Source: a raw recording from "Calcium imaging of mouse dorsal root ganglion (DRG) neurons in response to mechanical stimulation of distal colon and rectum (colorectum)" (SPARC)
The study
The authors image whole ganglia, ex vivo and still connected to the colorectum, to characterise how colorectal sensory neurons respond to mechanical and chemical stimuli and where these neurons lie. VGLUT2-Cre mice express GCaMP6f (brighter when calcium rises) in VGLUT2 sensory neurons.

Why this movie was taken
It is one of many recordings across mice, spinal levels and stimuli, not chosen for what it shows. It films the L2 ganglion of a female mouse (20.1 weeks, zymosan group). The file name indicates mucosal shear (fluid flow along the colorectal lining); onset times are not recorded. Only a small share of a ganglion's neurons serve the colon. Widefield; 175 frames, 0 to 34.8 s (about 0.2 s apart), one kept in 12 of 2100, so brief events can be missed. Scale not recorded; the record's pixel size and frame rate do not fit this file. Top: fluorescence as deposited, reduced in size. Bottom: same field, aligned, each spot's rise over baseline relative to its surroundings (black none, white 4%), lightly smoothed. It hides field-wide changes; focus shifts, movement or debris can light it up, and rings or crescents are probably dust.

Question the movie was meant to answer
Do any neurons in this ganglion change calcium during the recording, and if so which, when and for how long?

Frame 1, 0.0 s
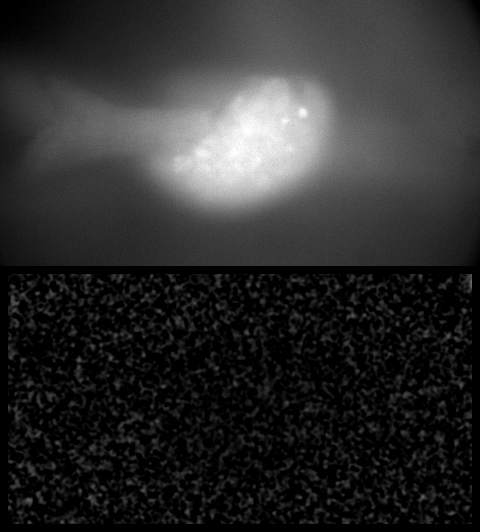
The L2 dorsal root ganglion packs together the cell bodies of sensory neurons, each sending one axon branch to the periphery and another into the spinal cord. A few of these neurons innervate the colorectum; most serve other tissues. When flow shears the mucosa, mechanically gated channels in colorectal endings can depolarise them, and action potentials travel up the axon. Spikes that invade the soma open voltage-gated calcium channels, so GCaMP6f brightens within a fraction of a second and dims more slowly as calcium is pumped out or buffered. A responding neuron should therefore appear as an isolated, soma-sized spot with a fast rise and slower decay, while its neighbours stay dark.

Here the ganglion glows as a dense oval of VGLUT2 neurons, tapering into a paler trunk of nerve or root where axons run without cell bodies. A few somata outshine the rest, notably one near the rounded end away from the trunk. That brightness alone does not mean firing: it could reflect stronger GCaMP expression, raised resting calcium in a stressed cell, or a shallower position. The rise-over-baseline map shows only fine speckle inside and outside the ganglion, so no neuron is detectably above its baseline, and the population looks quiet at the start.

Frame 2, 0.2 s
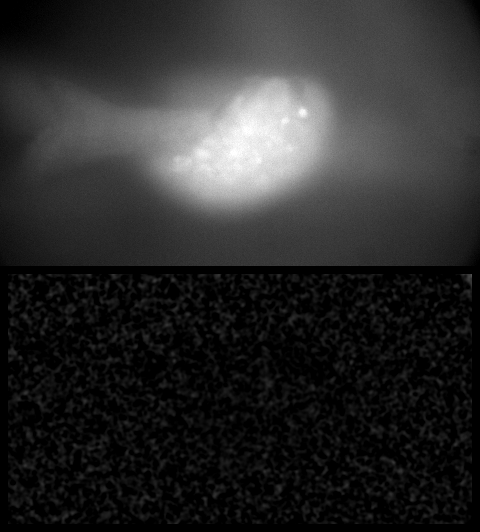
The sensory neurons stay at resting calcium over this first fifth of a second: no soma-sized spot rises above baseline, and the faint speckle rearranges completely between frames, inside and outside the ganglion alike, as camera noise does and a calcium transient would not. GCaMP6f in a soma usually takes several tenths of a second or more to dim after a burst of spikes, so a neuron firing strongly just before the recording should still stand out now, and none does.

The bright soma near the rounded end keeps its brightness without registering a rise, which fits steady expression or steadily raised calcium better than a burst starting now. The quiet does not rule out single spikes, whose small somatic calcium rise could be lost in the glow from out-of-focus neurons. Nor does it show whether flow has reached the mucosa, since stimulus onset is unknown.

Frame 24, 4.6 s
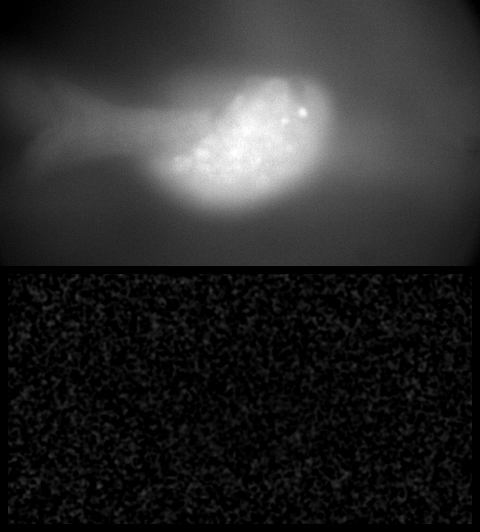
The sensory neurons remain at resting calcium through the first 4.6 s: no soma rises above its baseline and stays up from one sampled moment to the next, and the speckle over the ganglion is no stronger than over the cell-free surroundings. The bright soma near the rounded end also holds steady over seconds, which weakens the idea that it is firing in separate bursts, since its calcium would then rise and fall. Steady tonic firing could still be hidden, because it would be absorbed into the cell's own baseline.

Silence is plausible here. In other recordings many colorectal afferents fire little or nothing without a stimulus, and most neurons in this ganglion serve other tissues. Zymosan inflammation can sensitise colorectal endings, but no ongoing bursting shows in these cells. Either flow has not yet begun, or it has not driven any visible neuron hard enough; the movie cannot separate these.

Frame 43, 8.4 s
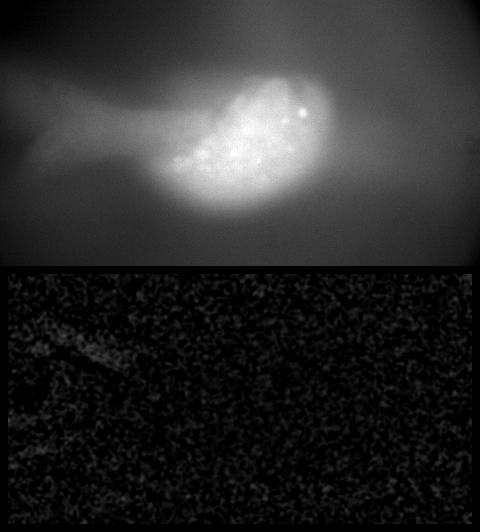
One sensory neuron probably gives a small, brief calcium rise in this interval, and at its end the trunk moves. A faint soma-sized spot near the bright somata of the rounded end appears at 6.2 s, peaks at about 1% near 6.4 s and fades by about 7.0 s, with a weaker swell up to about 8 s. One or a few spikes would give so small and short a signal. It stands only modestly above the noise, but the same place also brightens in a second recording of this ganglion, so a real neuron lies there. A dimming of about 1% near 7 s affects the whole field, cell-free areas included, so it is a lighting change and not calcium.

At 8.4 s the trunk shifts sideways relative to the ganglion. One of its margins dims in the direct fluorescence while the opposite margin brightens, as displacement requires and an axonal calcium rise would not produce; the oblique band in the rise map marks that moving edge. Flow starting in the still-attached colorectum could tug on the trunk, but so could bath movement or handling, so this does not fix stimulus onset. No neuron has yet given a sustained response.

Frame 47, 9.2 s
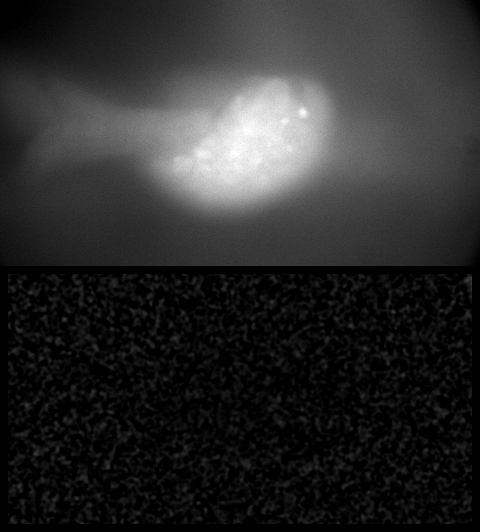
The trunk swings sideways by about a fifth of a soma's width and settles back, while the sensory neurons stay near resting calcium. The displacement peaks at 8.6 s, shrinks through 8.8 and 9.0 s, and is gone by 9.2 s. Its two margins change in opposite directions in the direct fluorescence throughout, which identifies movement; calcium entering the axons would brighten the trunk as a whole. A sharp departure and a slower return over about half a second fit a tethered, elastic nerve that is pulled and then recoils.

The trunk was steady for the first 8 s, so something began to act on the preparation here. The start of flow through the attached colorectum is one candidate; a contraction of its muscle or handling of the bath are others. No soma brightens during the swing or just after it, so the tug itself has not yet evoked a detectable response.

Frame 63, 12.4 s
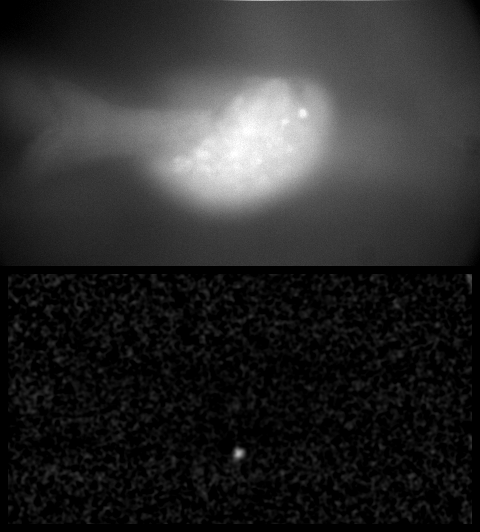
One sensory neuron near the ganglion's long margin, away from the bright somata, now raises its calcium, the first strong and sustained response in the movie. A compact, soma-sized spot is absent at 10.2 s, appears at 10.6 s, jumps again at 11.2 s, sags by 11.8 s and then climbs steeply from 12.0 s, always in the same place. Each upward step is followed by a partial fall, larger than the noise, before the next adds to it. Spikes or short bursts arriving every 0.6 to 0.8 s would do this: in an earlier study of this preparation, GCaMP6f in DRG somata summed at rates above about 0.5 Hz and resolved single spikes up to about 4 Hz (PMC6513768). The steep climb at 12.0 s then suggests faster firing.

The rise reaches only 2 to 3%, probably because glow from overlying or neighbouring cells dilutes it. Movement is not the cause, because the ganglion begins to shift only from about 11.8 s, after the first two steps, and the brightest somata do not light up with it. The response begins about 2 s after the trunk's swing. Mucosal shear could be driving this cell, though spontaneous firing remains possible without a known onset.

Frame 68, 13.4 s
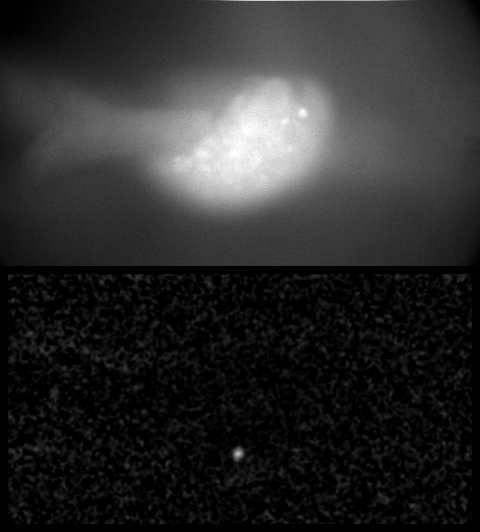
The responding neuron near the ganglion's long margin reaches its peak and holds its calcium high for the rest of this second, so entry is now roughly balancing removal. Its spot climbs to about 3% above baseline by 12.6 s and stays near that level, in the same place and at the same size, to 13.4 s. In an earlier study of this preparation somatic GCaMP6f usually returned to baseline within 1 to 2 s (PMC6513768), so a plateau favours continued firing at a fairly steady rate over one short burst. Slow clearance, for example by mitochondria taking up calcium and releasing it again, could also prolong the signal.

The ganglion itself shifts by less than a tenth of a soma's width, most at 13.0 s, and is nearly back by 13.4 s, while the spot neither grows nor fades with it. That separates the response from movement. The trunk also begins to move again by 13.4 s. No other soma joins in; this fits sparse colorectal innervation, but it does not show that this cell serves the colon or that shear is driving it.

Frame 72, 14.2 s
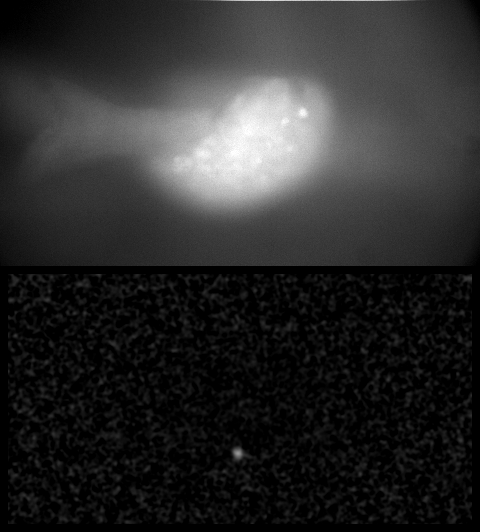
The responding neuron near the ganglion's long margin may be starting to clear its calcium. Its spot stays in place and bright through 13.8 s, then weakens to about 2.4% above baseline at 14.2 s. If the decline continues, firing has probably slowed or stopped, letting pumps and buffers outpace entry; a small focus change or noise could also explain so modest a dip. No other soma joins in.

The trunk swings again, about half as far as the first time: its displacement grows from 13.4 s, peaks at 13.6 s and is gone by 14.0 s, about 5 s after the earlier swing. It again fits a brief tug and recoil, from colorectal contraction, flow or the bath. The neuron stayed dark during the first swing and was already active before this one, so its calcium does not simply follow trunk movement.

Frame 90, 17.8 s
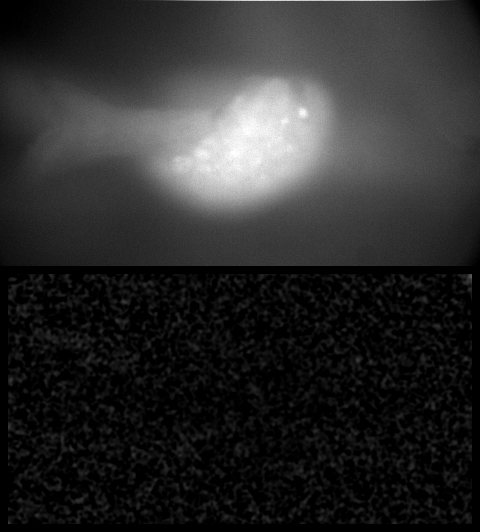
The responding neuron near the ganglion's long margin returns its calcium to baseline, confirming that the dip at 14.2 s began a real decline. Its spot dims in place at 14.8 and 15.4 s, is only a trace by 16.0 s, and is lost in the speckle near 17 s. The visible response thus lasted about 6 s: a stepwise climb, a short plateau and a fall. The fall is quick at first, nearly halving by 14.4 s, then slower, with a time constant of about 1.7 s overall and no second burst. Firing probably stopped or tapered off while pumps and buffers cleared the remaining calcium; a few late spikes could have stretched the tail.

As the neuron falls silent, the trunk begins to swing rhythmically. After 14.8 s it shifts back and forth roughly every 0.7 s, by a tenth of a soma's width or more, against almost no movement in the first 8 s. A pulsed flow through the colorectum or bath would do this, and the beat seems fast for slow gut contractions, though sampling at 0.2 s could disguise a faster one. If these pulses are the shear stimulus, the cell stopped firing while the stimulus continued, as an adapting ending would. No other soma responds.

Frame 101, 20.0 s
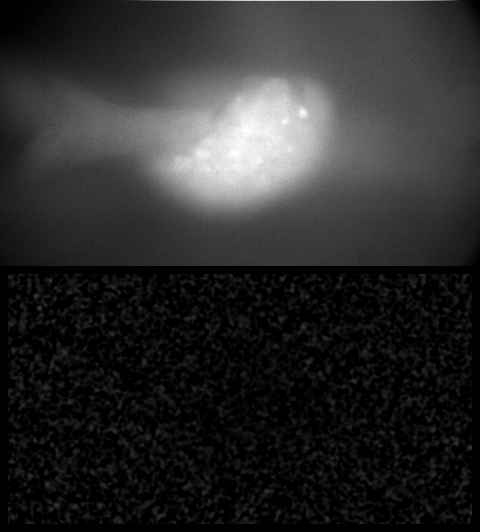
The sensory neurons are all back at resting calcium, and the cell that responded near the ganglion's long margin stays silent. No spot reappears there at any sampled moment from 17.8 to 20.0 s, so its response stands as a single episode with no detectable afterdischarge or second burst for about 3 s. Sparse single spikes could still go unseen beneath the surrounding glow.

The trunk meanwhile keeps its beat, swinging at 17.8, 18.4, 19.0 and 19.8 s and returning between. So regular a movement fits a mechanical drive, such as pulsed flow, better than irregular handling. The neuron fired before this rhythm set in and does not answer its individual beats. If the rhythm reports flow over the mucosa, then the ending has adapted or this cell was never driven by shear; if it comes from the bath, the stimulus may already be over. The movie does not separate these.

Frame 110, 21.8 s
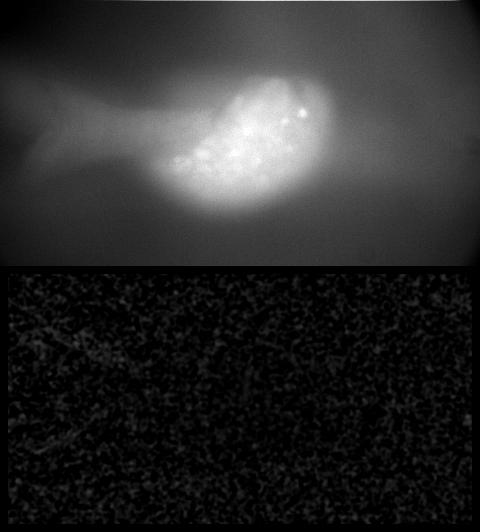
The trunk keeps swinging rhythmically, while the sensory neurons give no sustained calcium response. It moves one way at 20.4, 21.2 and 21.8 s and back between, furthest back at 20.8 s and furthest forward at 21.8 s, where the trunk margin and the other branch light up together as paired oblique streaks. The streaks reverse with the direction of movement, as edges of displaced tissue do. These beats continue the spacing of about 0.7 s set earlier, so whatever pulls on the nerve, perhaps pulsed flow, is still acting.

Among the bright somata at the trunk end of the ganglion, one faint soma-sized spot appears at 20.4 s, is barely traceable at 20.6 s and is lost by 20.8 s. It could be a brief burst, but noise or a small focus change explains it as well. The neuron that responded earlier stays silent through these beats.

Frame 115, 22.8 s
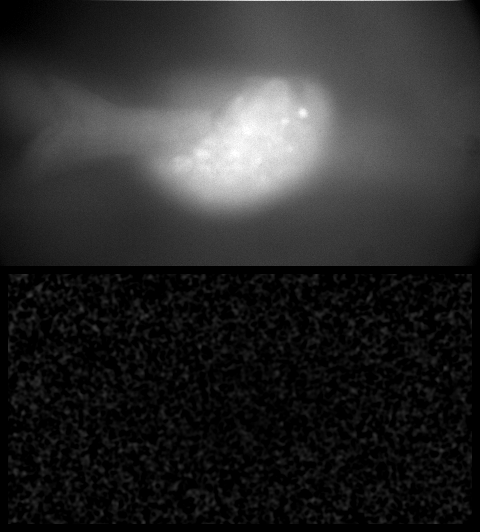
The trunk completes another beat within this second, and the sensory neurons stay at resting calcium. The paired streaks of 21.8 s are gone by 22.0 to 22.2 s, because the nerve has swung back; it moves out again, less far, at 22.4 s and returns by 22.8 s. GCaMP6f usually takes a few tenths of a second or longer to dim after a spike volley, so a change this abrupt, repeated on a beat, is movement and not axonal calcium.

No soma brightens with these beats. The neuron that responded near the ganglion's long margin has now been silent for more than 5 s, about as long as its response lasted. A mechanical rhythm strong enough to shake the trunk therefore does not excite its soma or axon, which further separates that cell's firing from movement of the nerve itself. Whether the same rhythm is shearing the mucosa remains unknown.

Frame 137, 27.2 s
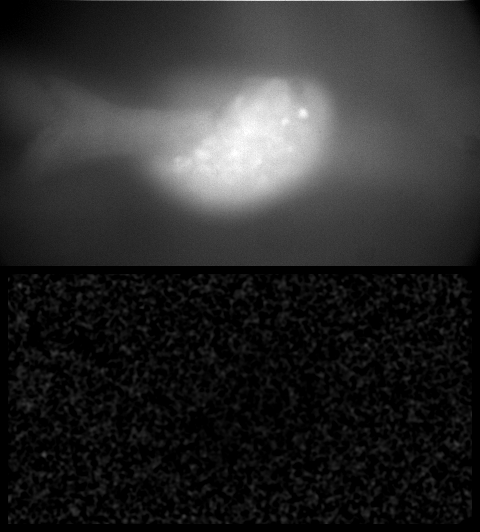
The sensory neurons stay at resting calcium for another 4.4 s: no soma-sized spot rises and persists, and the neuron that responded near the ganglion's long margin has now been undetectable for about 10 s. Its calcium rise remains the only strong response so far. One isolated episode with so long a silence fits a brief stimulus, an ending that adapted, or a rare spontaneous discharge, and weighs against continuing strong drive to this cell. A weak, short burst could have been missed, but a repeat of the earlier 6 s response could not.

The trunk is still being driven. It swings at 23.2, 23.8, 24.6, 25.4, 26.0 and 26.8 s, keeping the beat of about 0.7 s, and the clustering over it near 26.4 and 27.2 s marks its edges between swings. The rhythm has now run for 12 s without recruiting any visible soma, so if it reflects flow, the shear is too weak for most endings here, or few of these neurons reach the sheared mucosa.

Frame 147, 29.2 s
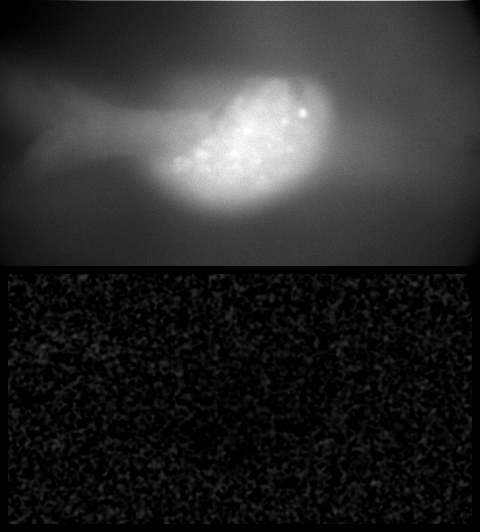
The sensory neurons stay at resting calcium for these two seconds: no soma-sized spot rises and persists, and the neuron that responded near the ganglion's long margin has now been undetectable for about 12 s. With samples only 0.2 to 0.4 s apart, even a modest burst lasting a second should have shown, so this silence is firmer than in the previous interval.

The preparation's movement changes character. After a weaker beat at 27.8 s, the ganglion itself slides by about a tenth of a soma's width, furthest at 28.8 s, and is returning by 29.2 s as the trunk swings out again. This resembles the slower shift near 13.0 s, just before the rhythm began, so the drive on the nerve may be changing again, for instance if flow is being altered or the colorectum is contracting. The earlier slow shift coincided with the neuron's plateau, but this one passes with the cell silent, which is further evidence that movement does not create the calcium signal.

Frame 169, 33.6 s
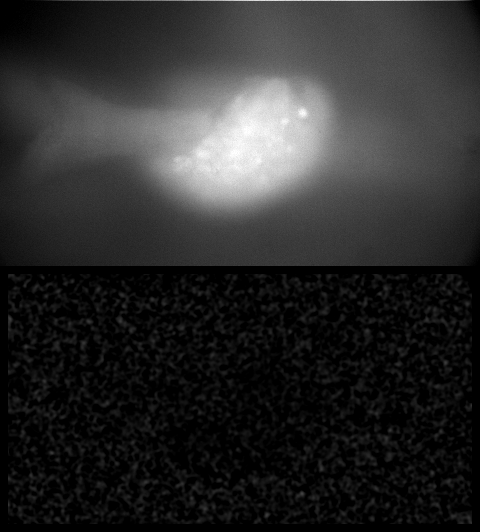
The sensory neurons stay at resting calcium almost to the end of the recording: no soma-sized spot rises and persists between 29.2 and 33.6 s, and the neuron that responded near the ganglion's long margin has now been undetectable for over 16 s. Its calcium rise of about 6 s therefore remains the only strong response. With samples 0.6 to 0.8 s apart, a weak, short burst could still have slipped through.

The trunk comes to rest. It makes one last large swing at 29.4 s and a sharp opposite jerk at 30.4 s, then stays within its early jitter, so the drive on the nerve has probably been switched off. Trunk movement thus filled roughly 8.2 to 30.4 s, with quiet on both sides, which looks like an applied stimulus such as flow. On that reading the neuron fired about 2 s after the stimulus began, stopped long before it ended, and gave no response at its end: a rapid or partial adaptation. A rare spontaneous discharge that happened to fall inside this window remains equally possible.

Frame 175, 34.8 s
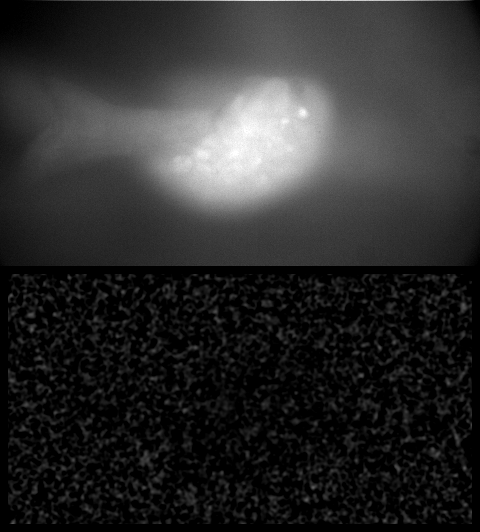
The sensory neurons end the recording at resting calcium: no soma-sized spot rises and persists between 33.6 and 34.8 s, the cell that responded near the ganglion's long margin stays silent, and the trunk is still. The speckle strengthens at 34.8 s over ganglion, trunk and cell-free surroundings alike, so it is noise, probably from less smoothing at the last frame, rather than the population becoming active.

Over the whole movie, one neuron gave a strong response, from 10.6 s to about 17 s, then stayed undetectable for nearly 18 s; a second, near the rounded end, probably gave a brief rise of about 1% at 6.4 s, before the trunk first moved. A spike train that started, held and stopped best explains the strong response. It fell within the period of trunk movement, as a shear-evoked burst might, yet it began before the regular beat and ended as that beat started. One strong responder fits sparse colorectal innervation, but without stimulus times neither shear sensitivity nor a colorectal target is shown. Weak or sparse firing in other cells could remain hidden in the glow.

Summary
Sensory neurons in this L2 ganglion send axons to peripheral tissues, a minority to the colorectum. When spikes reach a soma, calcium channels open and GCaMP6f brightens; pumps and buffers then restore resting calcium.

The visible population was nearly silent. One neuron near the ganglion's long margin raised its calcium in steps from 10.6 s, reached about 3% above baseline at 12.6 s, held until about 14.0 s, and fell with a time constant of about 1.7 s, disappearing near 17 s. It stayed undetectable to 34.8 s. Repeated spiking that started, held and stopped best explains this, though slow calcium clearance may have prolonged the signal. A second neuron, near the bright somata of the rounded end, probably gave a brief rise of about 1% at 6.4 s.

The nerve or root trunk was still for 8 s, swung at 8.2 to 9.2 s and again near 13.6 s, beat about every 0.7 s from 14.8 to about 28 s, and rested after 30.4 s. Its two margins changed in opposite directions, so this was movement and not axonal calcium. It looks like an applied mechanical drive, perhaps pulsed flow. The strong response fell inside this period but did not follow the beats.

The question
Yes: one neuron near the ganglion's long margin clearly changed calcium, from 10.6 to about 17 s. Samples from 10.6 to 12.6 s show the rise, those to 14.0 s the plateau, and later ones the fall. The frames shown again here, at 0.0, 9.2, 17.8, 22.8 and 34.8 s, show only the quiet before and after. A second neuron probably changed briefly, at 6.2 to 7.0 s; its place also brightened in another recording of this ganglion. A one-off spot at 20.4 s is too weak to count.

The movie answers partly. Field-wide changes, sparse spikes and steady firing could be hidden, and without stimulus times shear cannot be named as the cause.

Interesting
1. The responding neuron may fire on its own. At the same place, a soma also fired once in one of two distension recordings of this ganglion, for about 4 to 5 s and starting before the trunk visibly moved, and was silent in the other distension and the other shear recording. Each focal layer gave one response and one silence, so focus does not explain it. Colorectal mucosal afferents are generally silent at rest and answer light stroking with a brief burst (PMC6288476), which fits this movie but not the distension response. I am fairly sure it is one cell, unsure of the cause. Record long baselines, then repeat timed shear.

2. The trunk's beat may report the shear stimulus. Similar beating fills the middle of the other shear recording, whereas the two distension recordings show weaker, less regular movement. If so, flow lasted roughly 20 s and the cell adapted early. The movement is certain, its source a guess, and sampling may disguise the true rate. Log the pump or valve while filming, and repeat with flow off.

3. The brightest soma, near the rounded end, stayed steady throughout. High GCaMP expression, shallow depth, or raised resting calcium in a stressed cell are all possible; I cannot choose. Ratiometric or lifetime calcium imaging, with a viability dye, would help.

